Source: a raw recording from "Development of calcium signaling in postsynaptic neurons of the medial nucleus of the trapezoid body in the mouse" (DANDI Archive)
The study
The MNTB is an auditory brainstem relay of glycinergic neurons, each driven by a giant glutamatergic synapse, the calyx of Held. The authors imaged calcium in brainstem slices from mice aged one day to three weeks, spanning hearing onset (about day 12), while giving transmitter receptor agonists or trains of electrical stimuli.

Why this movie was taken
It is one of many recordings collected to compare receptor-driven calcium signals across ages, and was not chosen for what it shows. Here NMDA, agonist of NMDA-type glutamate receptors, was applied to a slice from a male mouse at postnatal day 21. Application time and dose are not stored. Widefield GCaMP fluorescence brightens as calcium rises. Left: fluorescence, fixed contrast, no bleaching correction. Right: smoothed dF/F against the first 40 s, roughly bleaching-corrected using fading up to the last 40 s; dark grey is no change, black -3.6%, white about +11%. No motion correction or background subtraction. Paired light and dark edges suggest movement, slowly darkening cells may be bleaching, and horizontal bands or uniform shifts may be optical. 100 frames, every second raw frame, about 6 s apart, 0 to 595.4 s; pixels binned 4x4; scale not recorded; orientation may be rotated or mirrored.

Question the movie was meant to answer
Does fluorescence in MNTB cells change during a recording with NMDA at this age, and if so when, where and how much, as distinct from bleaching, movement or optical shifts?

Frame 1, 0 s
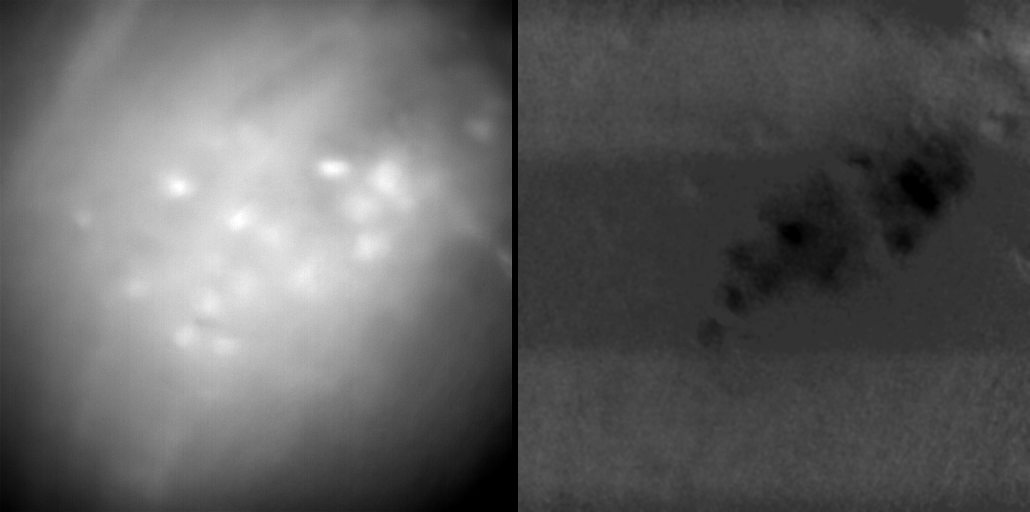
This is a slice through the mouse MNTB, where each principal neuron has a round soma gripped by one calyx of Held. In the intact brainstem, glutamate from that calyx opens AMPA and NMDA receptors, the neuron fires with precise timing, and it sends glycinergic inhibition to other auditory nuclei. NMDA receptors admit calcium, but they need glutamate and a co-agonist, and magnesium blocks them near resting potential. Earlier studies differ on maturation: NMDA receptor expression is reported to fall at this synapse, yet NMDA currents are also reported to persist and speed up, with GluN2A/2C subunits after hearing onset (both cited in PMC5541344). At day 21, over a week past that onset, bath NMDA tests how much calcium entry the neuron still allows.

About fifteen compact GCaMP-bright spots, probably somata, stand out from a diffuse glow of out-of-focus cells and neuropil. Their brightness reflects expression and focus as well as calcium, so it does not by itself show activity. In the dF/F map, an oblique band of cells and surrounding tissue sits below its own average for the first 40 s, by around 3% or more at the darkest spots. These cells may therefore brighten within that window, through a calcium rise or drift, and the reference may not be a true rest. The horizontal bands cross cell boundaries and are probably optical. No response can be claimed yet.

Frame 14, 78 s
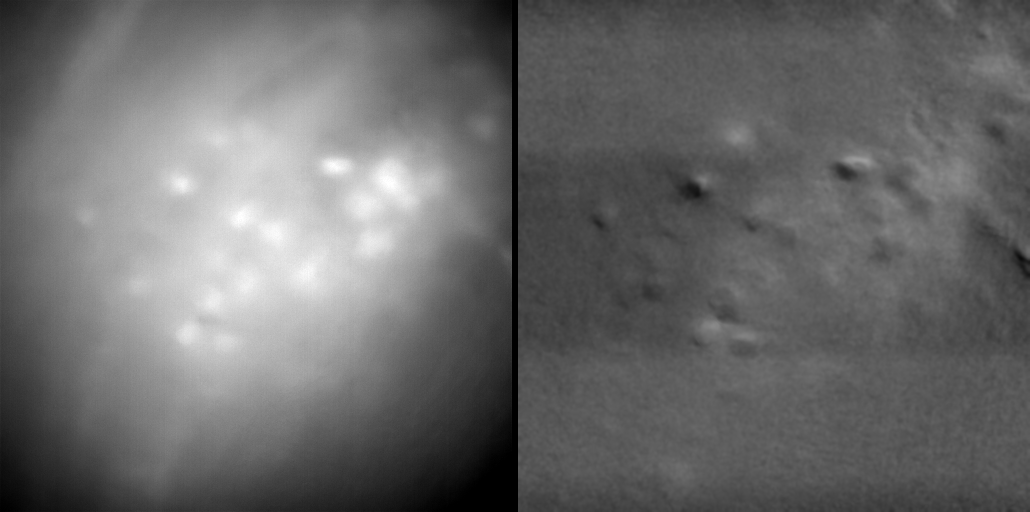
A group of MNTB neurons, with the tissue between them, probably raised their calcium from the start and then held it up. The oblique band that opened darkest in the dF/F map gains about 2.7% on tissue outside it by 36 s and 3.5% by 78 s, so the rise is steep at first and then levels. Individual somata stand out within it, such as several in the dense cluster and one near the centre, whose main step falls between 6 and 12 s. Two of the brightest somata nearby show no such step, which argues against a change in illumination, and other slices recorded with the same start lack it, so onset of the excitation light is an unlikely cause. Modest calcium entry or local settling into focus would fit, but NMDA cannot be named without the application time. Most of the rise lies inside the reference window, so the map understates it. The margins also dim at 6-12, 24 and 42-48 s in bands that cross cells, an optical flicker that enters the same reference.

The slice creeps from the outset, by about a tenth of a soma width per minute, and paired light and dark rims show it from about 36 s. One dim soma above the centre brightens from about 42 s and nearly doubles its small lead over its surroundings, through slow calcium entry or movement into focus.

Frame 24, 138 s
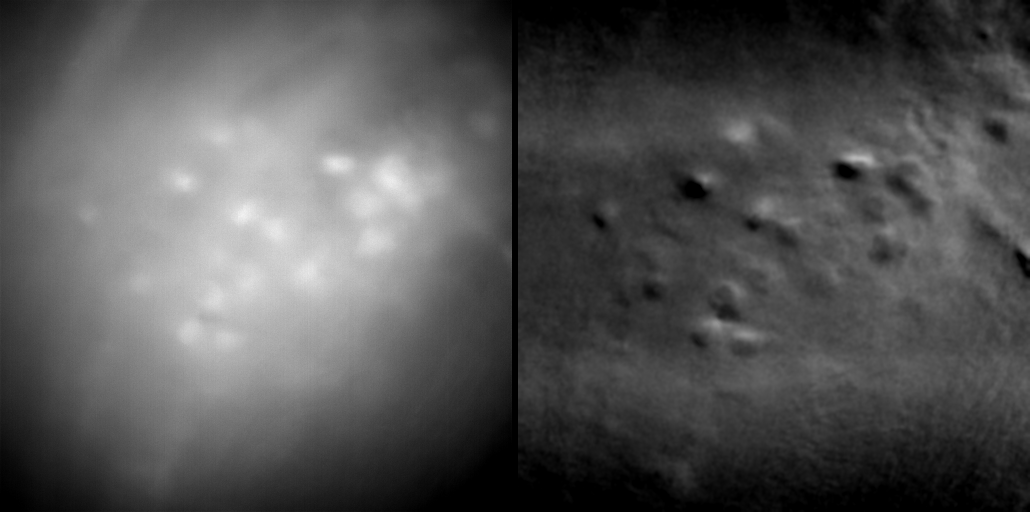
The MNTB neurons show no separable calcium response in this interval. The centre of the field brightens by about 1.5% in one 6 s step at 84 s, while the margins dim and then recover, and the whole field falls by about 3% in another single step between 96 and 102 s. Somata, the diffuse glow between them and the margins with few visible cells all share the fall almost equally. Bath NMDA can raise calcium in neuropil as well as somata, so sharing between cells and their surroundings does not exclude a response. The abruptness and the equal size out to margins with few cells do favour an optical cause. By 138 s the margins darken again in broad bands that ignore the cells. A small response common to all neurons could be hidden beneath these shifts.

The early lead of the oblique band of neurons is kept, with no new step. The slice keeps creeping, by now nearly half a soma width in all, and several somata, including the central one, show stronger paired dark and light rims, so their calcium is harder to judge in the map. The dim soma above the centre reaches its greatest lead, about twice its starting value, by 114-138 s and levels off. Creep within the plane cannot explain this, because the lead persists when the cell is followed, so calcium or focus remain.

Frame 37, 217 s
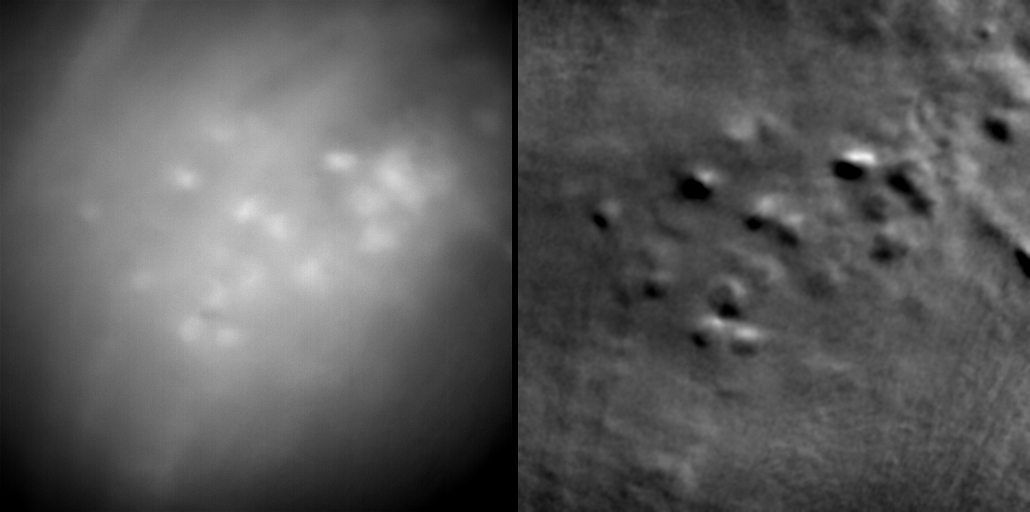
The MNTB neurons still show no distinct calcium rise. Several somata in the dense cluster, and one of the two lowest, instead lose roughly a tenth of their lead over the surrounding tissue, even when each cell is followed as it moves. This is the opposite of what calcium entry through NMDA receptors would produce. GCaMP bleaching or focus drift is the likeliest reason, since raw fluorescence also fades across the slice, though a slow decline in calcium after the early rise cannot be excluded. The dF/F map overstates these losses, because each soma is also leaving the place where its reference was taken.

The dim soma above the centre loses part of its lead and now has uneven light and dark patches in the map. Followed as it moves, it has risen and is now slowly falling back, without a matching change in its neighbours. A passage through focus is likely, although a small calcium rise with recovery remains possible.

The marginal darkening seen at 138 s deepens at 144 s, is gone by 150 s, returns briefly at 174 and 204 s and clears again by 217 s, which supports reading it as intermittent and optical. The slice has now crept by rather more than half a soma width, at a steady pace, so the paired rims on the other somata and the tissue edge keep strengthening.

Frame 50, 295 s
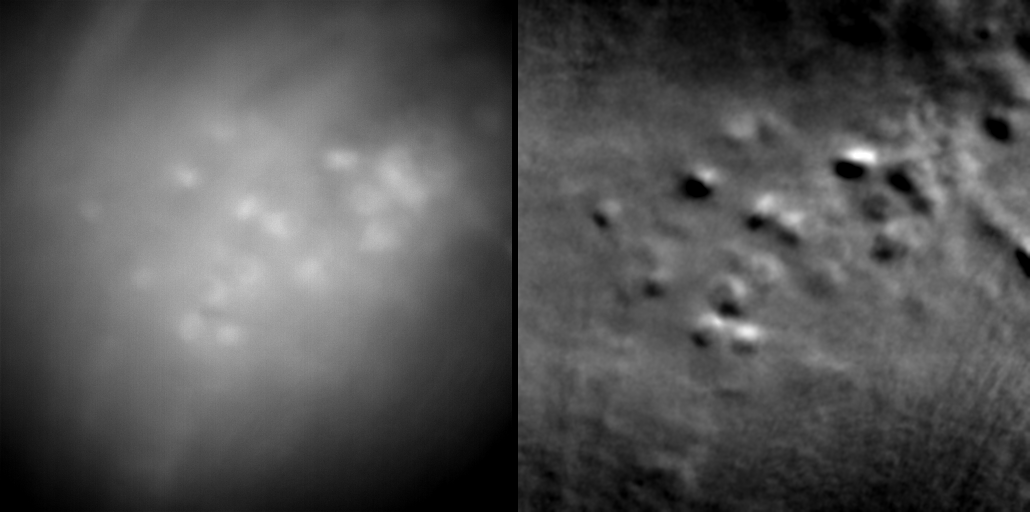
The MNTB neurons still show no calcium response that could be assigned to NMDA, but two somata brighten slightly on their own. One of the two lowest somata gains about one percentage point over its surroundings, and one of the central pair gains nearly as much between about 240 and 275 s. Both gains persist when the cells are followed as they move, so in-plane creep does not explain them. Faint cluster somata continue to lose ground over the same time. Gains in some cells beside losses in others fit a slow change of focus or tilt at least as well as calcium entry.

Separately, the somata and the diffuse glow between them rise together by about one percent in dF/F in a single 6 s step at 247 s, and by a further fraction of a percent by 295 s, while raw fluorescence continues to fade. A step this abrupt and broad is more likely an illumination shift than calcium entering through NMDA receptors, with imperfect bleaching correction adding to the slower part. Weak neuropil calcium remains possible. The margins darken at 241-253 s, recover by 259 s, dip at 277 s and darken again at 295 s, repeating the optical fluctuation.

The slice's creep slows to about half its earlier pace. A large somatic calcium rise would show here; one near a percent cannot be told from focus.

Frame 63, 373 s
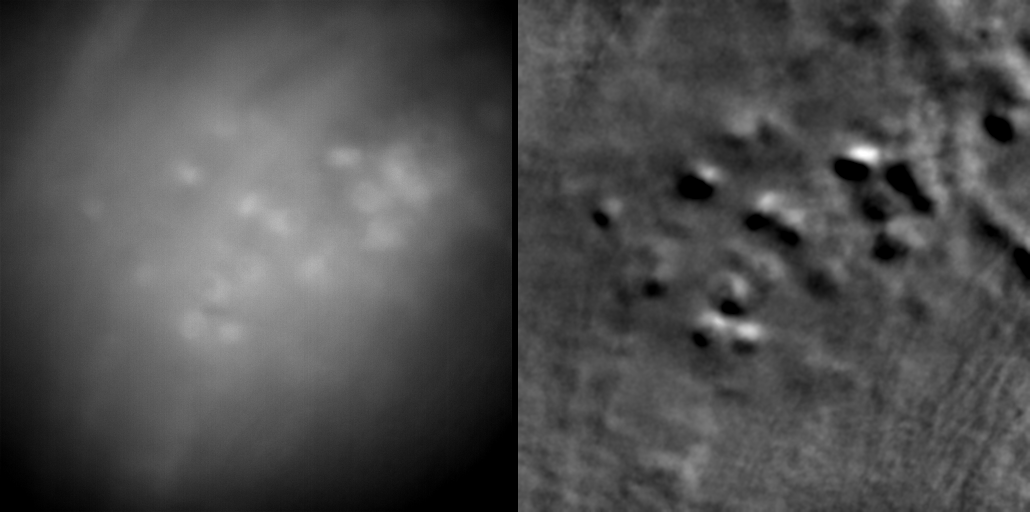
The MNTB neurons still show no calcium rise that could be assigned to NMDA. The central pair keeps most of its lead over the surrounding tissue when followed, the one that brightened falling back partway, while the cluster somata lose a little more. The lowest soma that brightened holds its gain, so it neither builds into a response nor clears.

A faint soma between the central pair and the dense cluster appears to darken steadily in the map. The dark patch lies on the side it is leaving, and the soma itself, a little further along the direction of creep, stays as bright against its surroundings as before. The darkening is therefore mostly a vacated place, not a fall in that cell's calcium. The dark patches that deepen and widen on the central pair and in the cluster have the same origin in part, with bleaching or loss of focus adding to them in the cluster.

The margins stay dark to 307 s, recover at 313 s, darken again at 319 s and clear by 325 s, with a smaller dip at 361 s, so that optical flicker does not explain the cellular changes. The slice creeps again at its earlier pace, and some paired rims strengthen. A light patch beside a darkening one in the cluster is weak evidence of calcium entry. A small NMDA response could still be masked by these changes.

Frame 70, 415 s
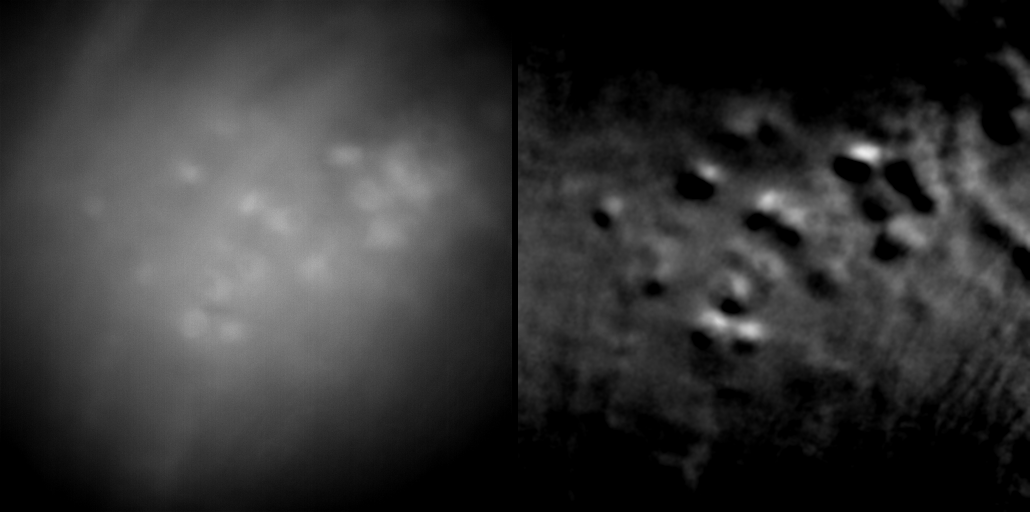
The MNTB neurons show no calcium rise that could be assigned to NMDA. From 373 to 415 s each soma keeps almost the same lead over its surroundings when followed, while its dark trailing side widens a little in the map. That widening shows that the slice is still creeping, at the same pace as in the preceding minute. The faint soma between the central pair and the dense cluster also keeps its brightness beside the dark place it has left.

Two abrupt changes occur, at 391 and 415 s. Each time the tissue on two opposite margins loses several percent in one 6 s step while the band containing most somata is largely spared, and the first loss has fully reversed by 397 s. Even there, the cells keep their contrast with the tissue around them. Losses that follow broad bands rather than cells repeat the earlier optical fluctuation, and do not suggest falling calcium.

If NMDA is already in the bath, the mature neurons admit too little calcium to show here, perhaps because of few receptors, magnesium block or strong buffering. Alternatively, it may not yet have reached them.

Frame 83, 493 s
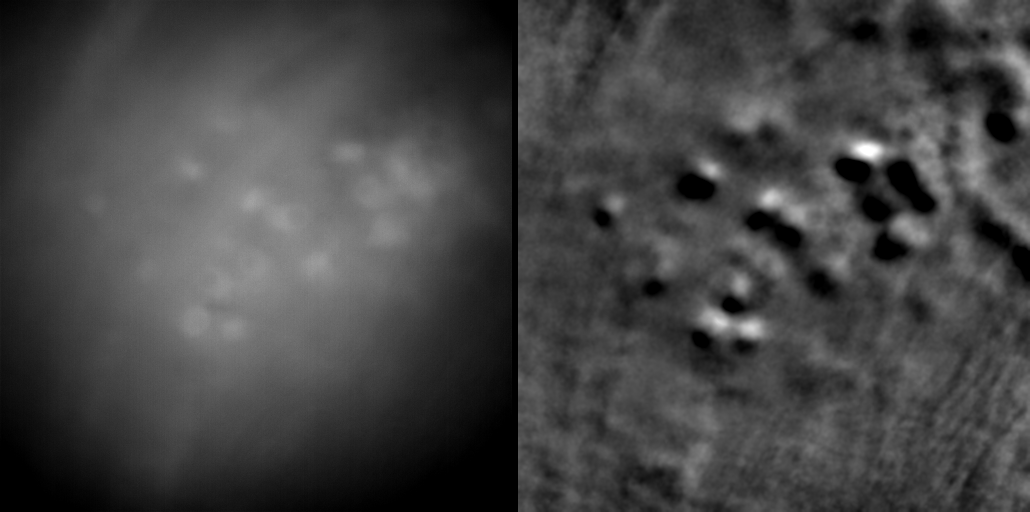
The MNTB neurons still show no calcium rise that could be assigned to NMDA. The light sides of the two lowest somata and of the cluster cells stay about as bright as before. The faint soma between the central pair and the dense cluster gains a black patch on its trailing side by about 457-469 s, where it used to lie. The soma itself does not fade against its surroundings, and it gains a little under one percentage point between 469 and 493 s. A gain that small in one cell could be calcium, but a slight change of focus is as likely. A dark patch within the cluster also deepens, as its cells move off.

The tissue on both margins regains its dF/F by 421 s, loses it again at 427 and 463 s, and recovers within a frame or two each time, while the somata keep their pattern of rims. So rapid and complete a recovery, along bands rather than cells, shows that these losses are optical.

The slice goes on creeping at an unchanged pace and has by now moved about one soma width, so the map compares most somata with tissue that once lay beside them. A large somatic response, of ten percent or so, should still have been visible; a small one could be hidden.

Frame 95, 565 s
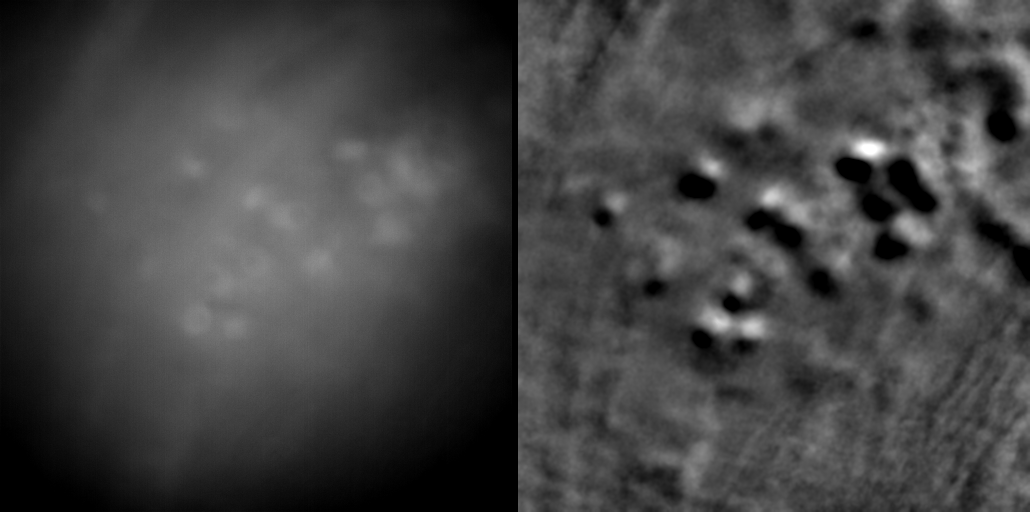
The MNTB neurons stay essentially flat, with no new calcium rise. The central pair and the lowest somata keep nearly the same lead over their surroundings when followed, and the faint soma between the central pair and the dense cluster holds most of the small gain it made by 499 s. Its dark patch remains on the side it has left. The paired light and dark sides therefore record displacement better than calcium, which pumps and exchangers would be expected to bring down once entry waned. They change little in the map partly because the dark sides have reached the bottom of its scale; the slice itself still creeps at nearly the same pace.

At 505 s tissue on two opposite margins darkens sharply, but it recovers by 511 s while the somata keep their pattern, so this is the same optical fluctuation.

The early rise in the oblique band of neurons remains the strongest candidate for calcium entry, and its cause is unknown. If NMDA reached these mature neurons, they show no large somatic response. Weak NMDA receptor entry, magnesium block or failed delivery could each explain this, and the bleaching correction could have hidden a slow rise shared across the field.

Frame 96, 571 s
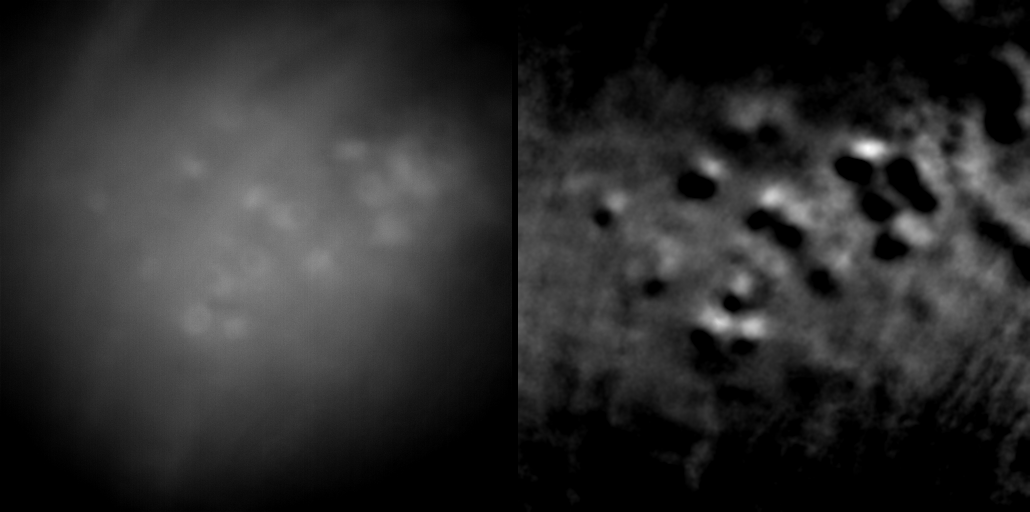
The MNTB neurons do not change their calcium visibly in this 6 s step. Tissue on two opposite margins loses several percent of its dF/F at once, while the band holding most somata dims far less. There, the central pair, the cluster cells and the faint soma between them keep their shapes and their contrast with the surrounding tissue. The dark areas beside the two lowest somata spread and merge, but these cells lie near the edge of the darkened band, so this is not a separate fall in their calcium.

A loss this abrupt, following broad bands and including regions with few visible cells, matches the reversible optical dips at 415 and 505 s. Calcium clearance by pumps and exchangers should instead follow the cells. This dip falls within the last 40 s used for bleaching correction, so that correction may be slightly biased, another reason not to read small, slow, field-wide trends as calcium.

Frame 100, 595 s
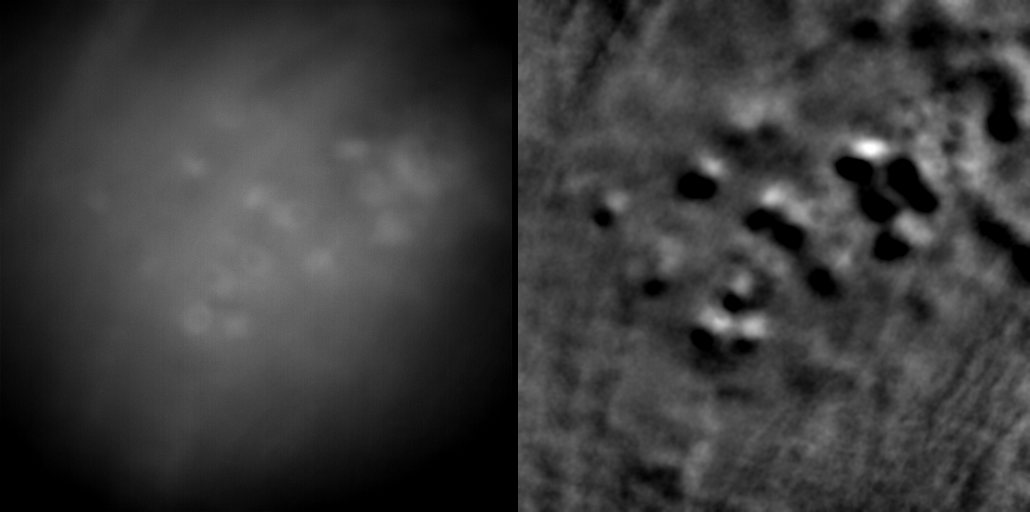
The MNTB neurons end the recording with no new calcium rise. By 577 s, one 6 s step after the dip, tissue on both margins has regained its dF/F, and the merged dark areas beside the two lowest somata have separated again, which supports reading that spread as optical. The central pair, the cluster cells and the faint soma between them then keep nearly the same light and dark rims to 595 s, as expected of cells that have shifted, by about one soma width in all, or faded, rather than cells now taking up or clearing calcium. The field's return to mid-grey is partly imposed by the bleaching correction, so it does not prove that calcium is at rest.

Over the whole recording, the clearest candidate for calcium entry is the rise of about 3.5% in an oblique band of neurons during roughly the first 70 s, and it cannot be tied to NMDA. Rises of one or two percent in single somata, notably the dim soma above the centre by 114-138 s, could be calcium or focus. A large somatic response is not seen. Weak receptor entry, magnesium block or failed delivery remain possible, and without the application time or a positive control in this slice these cannot be separated.

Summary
In the MNTB, each calyx of Held releases glutamate onto one glycinergic principal neuron. NMDA receptors can then admit calcium if a co-agonist is bound and depolarization relieves magnesium block. Pumps, exchangers and buffers limit the rise. Reports differ on whether NMDA receptors are lost here as hearing matures or persist with faster currents (both cited in PMC5541344), so a small response at day 21 would be plausible but not certain.

An oblique band of somata and the tissue between them gained about 2.7% on tissue outside it by 36 s and 3.5% by 66-78 s, mostly inside the reference window, then slowly lost part of this lead. The slice crept throughout, by about one soma width in ten minutes, at a steady pace except for a slowing around 217-295 s, and growing light and dark rims formed at somata. Cluster somata lost up to about half of their lead over the surrounding tissue while raw fluorescence faded; bleaching and focus drift explain this better than falling calcium. A few single somata gained one or two percentage points at different times. Some twenty abrupt losses at the margins, from 6 to 571 s, reversed within a few frames and ignored the cells, so they were optical.

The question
The movie answers partly. Fluorescence changes, but no change can be assigned to NMDA. The strongest candidate calcium rise is the early one, of about 3.5%, in some central and cluster somata and the tissue between them. Later candidates are smaller and confined to single cells: the dim soma above the centre, with twice its starting lead by 114-138 s and a slow fall after; one lowest and one central soma, about one point each between 200 and 300 s; and a faint soma, under a point, near 469-499 s. All survive following the cells as they move, but none can be separated from focus. Most other somatic signals in the map are paired rims from movement. In other slices of this dataset, a recording listed as NMDA at day 14 (its drug label is uncertain) shows a rise near 11%, peaking around 235 s, and NMDA at day 7 one of 11-13%. A large somatic response like these is not seen here, but a small, brief or field-wide one could be hidden. Without the application time, dose or a positive control in this slice, this does not show that mature neurons lack NMDA responses.

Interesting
First, the early rise involves an oblique group of somata and the tissue between them, while some bright somata nearby are spared. Five other recordings from this dataset show no comparable local rise in their first 40 s, so light onset alone is unlikely. It could reflect shared afferent activity, early agonist or local settling. Confidence is moderate that the rise is real and low for its cause. Repeating the recording without NMDA, then with tetrodotoxin or glutamate receptor blockers, would test it.

Second, one of the two lowest somata changes from a compact spot at 0 s to a wide disc with a faint rim by 565-595 s, while its neighbour brightens and then holds. The focal plane may now cut through cytoplasm around a nucleus with little GCaMP, which would support focus drift. Rings also appear in the day 7 NMDA recording as the cells respond, so swelling or a cytoplasmic calcium rise cannot be excluded. Confidence is moderate for a focus change and low for nuclear exclusion. Z-stacks with a nuclear dye would test it.

Third, well-separated somata shift in nearly the same direction, but not by quite the same amount: the cluster moves farther than the centre, and distances between cells grow by about 2% (median). This favours drift of the slice with slight stretching, though NMDA-driven swelling of a few percent could hide within it. Confidence is moderate for drift. Tracking cell spacing and soma area with a calcium-insensitive marker, with and without NMDA, would test it.

